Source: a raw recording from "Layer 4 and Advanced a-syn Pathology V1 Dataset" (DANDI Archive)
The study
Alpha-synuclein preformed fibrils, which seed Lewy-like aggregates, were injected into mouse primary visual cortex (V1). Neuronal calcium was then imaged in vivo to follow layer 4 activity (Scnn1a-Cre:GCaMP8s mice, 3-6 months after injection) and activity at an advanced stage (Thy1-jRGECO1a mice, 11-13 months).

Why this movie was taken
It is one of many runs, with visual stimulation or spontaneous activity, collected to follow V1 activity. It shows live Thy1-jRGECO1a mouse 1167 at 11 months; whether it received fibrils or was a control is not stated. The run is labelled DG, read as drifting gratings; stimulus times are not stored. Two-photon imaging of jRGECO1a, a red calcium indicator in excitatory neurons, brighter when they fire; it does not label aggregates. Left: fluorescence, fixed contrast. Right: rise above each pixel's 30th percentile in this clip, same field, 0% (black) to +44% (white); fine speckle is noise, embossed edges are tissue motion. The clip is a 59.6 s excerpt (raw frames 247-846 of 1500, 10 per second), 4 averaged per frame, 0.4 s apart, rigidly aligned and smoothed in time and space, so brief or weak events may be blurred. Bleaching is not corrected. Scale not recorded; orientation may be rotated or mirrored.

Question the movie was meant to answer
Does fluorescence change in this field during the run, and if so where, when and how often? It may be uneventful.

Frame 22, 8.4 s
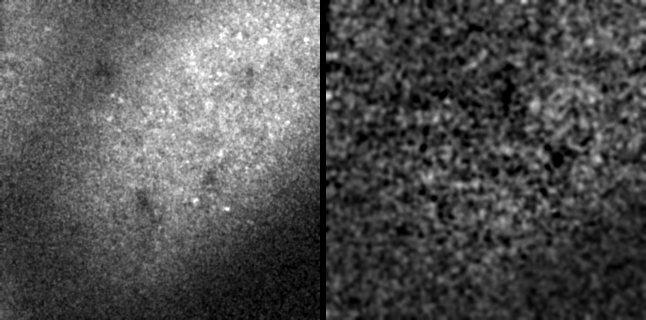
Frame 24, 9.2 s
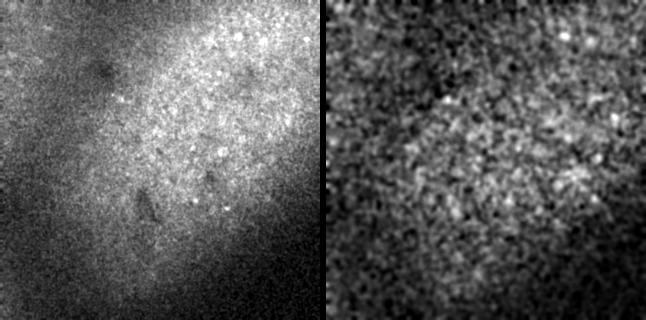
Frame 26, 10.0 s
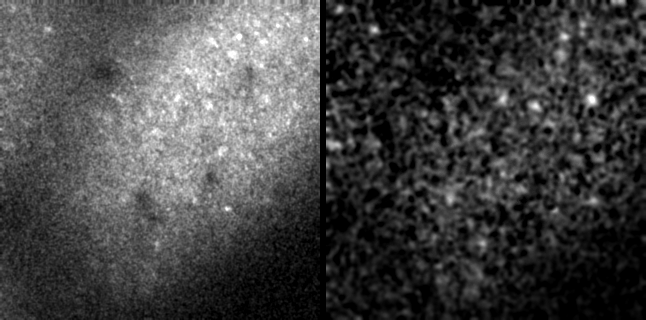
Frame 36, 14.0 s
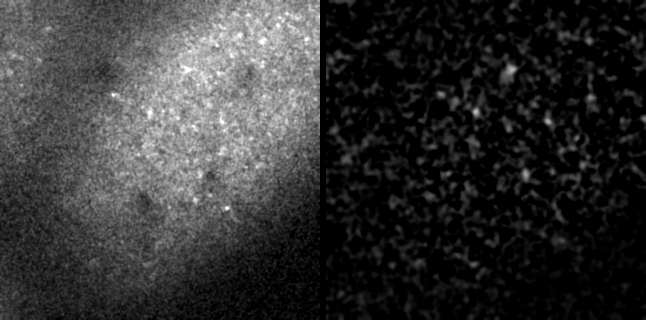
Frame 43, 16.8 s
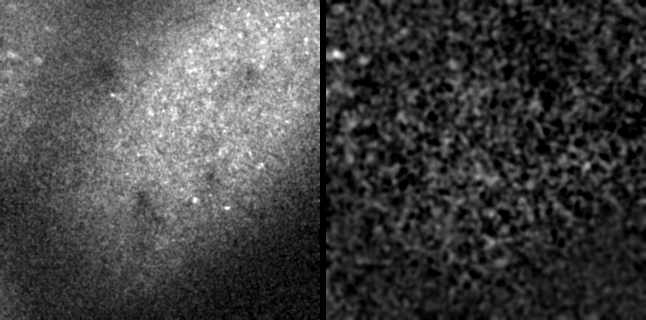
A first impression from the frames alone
The neuropil may rise every 16 s, on every fourth light step, as if one grating condition in a repeating set drives this field. The notes treat the neuropil swings as irregular and test only the 4 s cycle. Listed by time, tissue rises beyond the added light fall at 8.4-10.0 s (up to about 14%), 25.2-25.6 s (about 5%), 41.2-41.6 s (about 7%) and 56.8 s (about 4%), close to 16 s apart. Quiet frames also repeat roughly at that spacing: 6.4, 22.0, 38.8 and 54.4 s, and less strictly 18 and 34 s. Four steps per repeat would suit a fixed sequence of grating conditions in which one drives this patch most. Healthy V1 neuropil can be orientation-biased, but that is general knowledge and is not shown here. The pattern was found after the fact, covers under four periods, and has clear exceptions: rises at 5.2-5.6 s and 45.6-46.8 s. Slow arousal, vascular change or periodic depth change could also produce it.

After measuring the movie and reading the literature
Background glow jumps at every fourth stimulus flash
In this one recording of mouse visual cortex the diffuse background glow jumped most at 4 of 15 light steps, each four steps (about 16 seconds) apart, but none of three other grating recordings showed this, so whether one grating direction causes it is untested.

The tests that would decide the cause could not be run: the stimulus order, the other 900 raw frames and any pupil or running record are missing. Also, 0 of 3 other grating runs repeat the rhythm. The claim therefore covers one clip.

Within that clip the rhythm is in the pixels. A dark corner brightens about every 4 s, marking 15 steps of added light. With it subtracted, the neuropil jumps 15.0, 6.0, 11.9 and 9.1% at steps 3, 7, 11 and 15, while none of the 11 others exceeds 4.4%. Shuffling gives p=0.003, p=0.01 after searching groupings of 2-7, and p=0.001 against autocorrelated surrogates; the same four steps lead in 6 of 7 analysis windows, and dropping any one of five tested steps leaves p<0.01. It survives no, full or 1.5-fold light subtraction, although at 1.5-fold one step loses its rank. Six of six regions rise together, and in-plane motion and image match do not follow the trace.

Several measurements go against a strict 16 s cycle. Levels are also high at 5.2 and 43-45 s, the deepest troughs are 36 s apart, and the whole-trace period search gives family-wise p=0.115. A spontaneous run of the same mouse, without gratings, gives a nominal 16 s fold (p=0.038), so slow brain-state swings may imitate one.

Is it one grating? An ordered eight-direction set would return each orientation every four steps, but that is inference. Pixel patterns in the three other grating runs hint at an eight-step repeat (combined z=3.08; spontaneous -0.14); this was found after the fact, weakens with regions of interest, and fails to stand out in a frame-lag version. Here, evoked maps at the four strong steps do not resemble one another at cell scale (r=-0.03). That test misses weak tuning.

Averaging and smoothing treat all steps alike, so they should not favour every fourth; choosing a 59.6 s excerpt could have caught an accidental alignment.

Seen: step-locked, field-wide jumps at 4 of 15 steps. Untested: cause, orientation, arousal. I give about 55% to state-like fluctuation that lined up by chance, about 30-35% to a grating preference, and the rest to light, depth or blood flow. The nearest opened paper, PMC5519560, already shows grating-driven, coherent neuropil in mouse V1, with direction information nearly lost on averaging. All that is left as new is the four-step recurrence in one clip; it says nothing about alpha-synuclein.

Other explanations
(B) One grating condition drives the field most (about 35%), for example one orientation returning every fourth step of an ordered eight-direction set. For: step-locked, specific to 4 and its multiple 8, 16 s fold kept without the first 16 s; a post hoc hint of an eight-step repeat in pixel patterns of the 3 other grating runs (z=2.06, 1.84, 1.44; combined 3.08; 2 spontaneous runs -0.14). Against: 0 of 3 other runs show the neuropil rhythm; the hint weakens with regions of interest (combined z=1.97, lags 11-12 larger) and is not separated from spontaneous runs by a frame-lag version. In this movie patterns do not repeat at lag 4 (z=-1.06) or clearly at 8 (z=0.93); evoked maps at the four strong steps do not match at cell scale (mean r=-0.03) and barely at coarse scale (0.10). That null is weak: injected tuning of 0.5 SD was missed, 1 SD found only at period 4.
(C) Stimulus light in the detector, under 5% for the four-step part: it makes the 4 s step, but the grouping survives 0-1.5x removal.
(D) Motion, depth or vascular change, about 5-8%: in-plane shift and image match do not follow the trace; depth and blood flow were not measured.
(E) Processing: four-frame averaging and 1-2-1 smoothing act alike on every step and cannot favour every fourth (inference); rigid alignment left at most 0.4 px. Excerpting 59.6 s of 150 s could have produced an accidental alignment; this is counted under (A).

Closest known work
PMC5519560 (opened in passages), the nearest: mouse V1 layer 2/3 neuropil responds reliably to drifting gratings, fluctuates coherently over at least 200 um, and patch populations carry direction information, but averaging across patches drops decoding to near chance. Same: grating-driven, field-wide neuropil. Differs: GCaMP6s/OGB, no periodic whole-field rise in the passages read. Left as new: only that the whole-field rise recurs every fourth step, in one clip; the averaging result argues mildly against reading this as one preferred grating.
PMC6181368 (opened in passages): Thy1-jRGECO1a V1 cells tuned to gratings in eight directions, anesthetized mice. Differs: cells, no neuropil rhythm.
PMC8853659 (passages; nothing specific found). PMC5105162 (abstract only): rapid cortical-state fluctuations tied to pupil; no stimulus-step rhythm.
PMC8643497 (abstract only): cortical dysfunction after alpha-synuclein seeding; no such rhythm in the abstract.
PMC10409754 (abstract only): grating edges induce orientation tuning in superior colliculus; another structure, a lead only.

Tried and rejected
First spatial-pattern tests for a repeating sequence were biased by slow drift (spontaneous movies also rose at long lags) and were replaced by permute-then-detrend and regions of interest. A frame-lag version gave comparable values near 28-36 s in spontaneous runs, so it does not support a 32 s repeat. Light-step size as a read-out of the sequence: no four- or eight-step structure here (r=0.08, -0.12). Neuropil cycle-lag test in this movie: lag 4 only p=0.055, lag 8 p=0.016, but lag 9 also p=0.028. A fibril effect cannot be tested: treatment is not recorded.

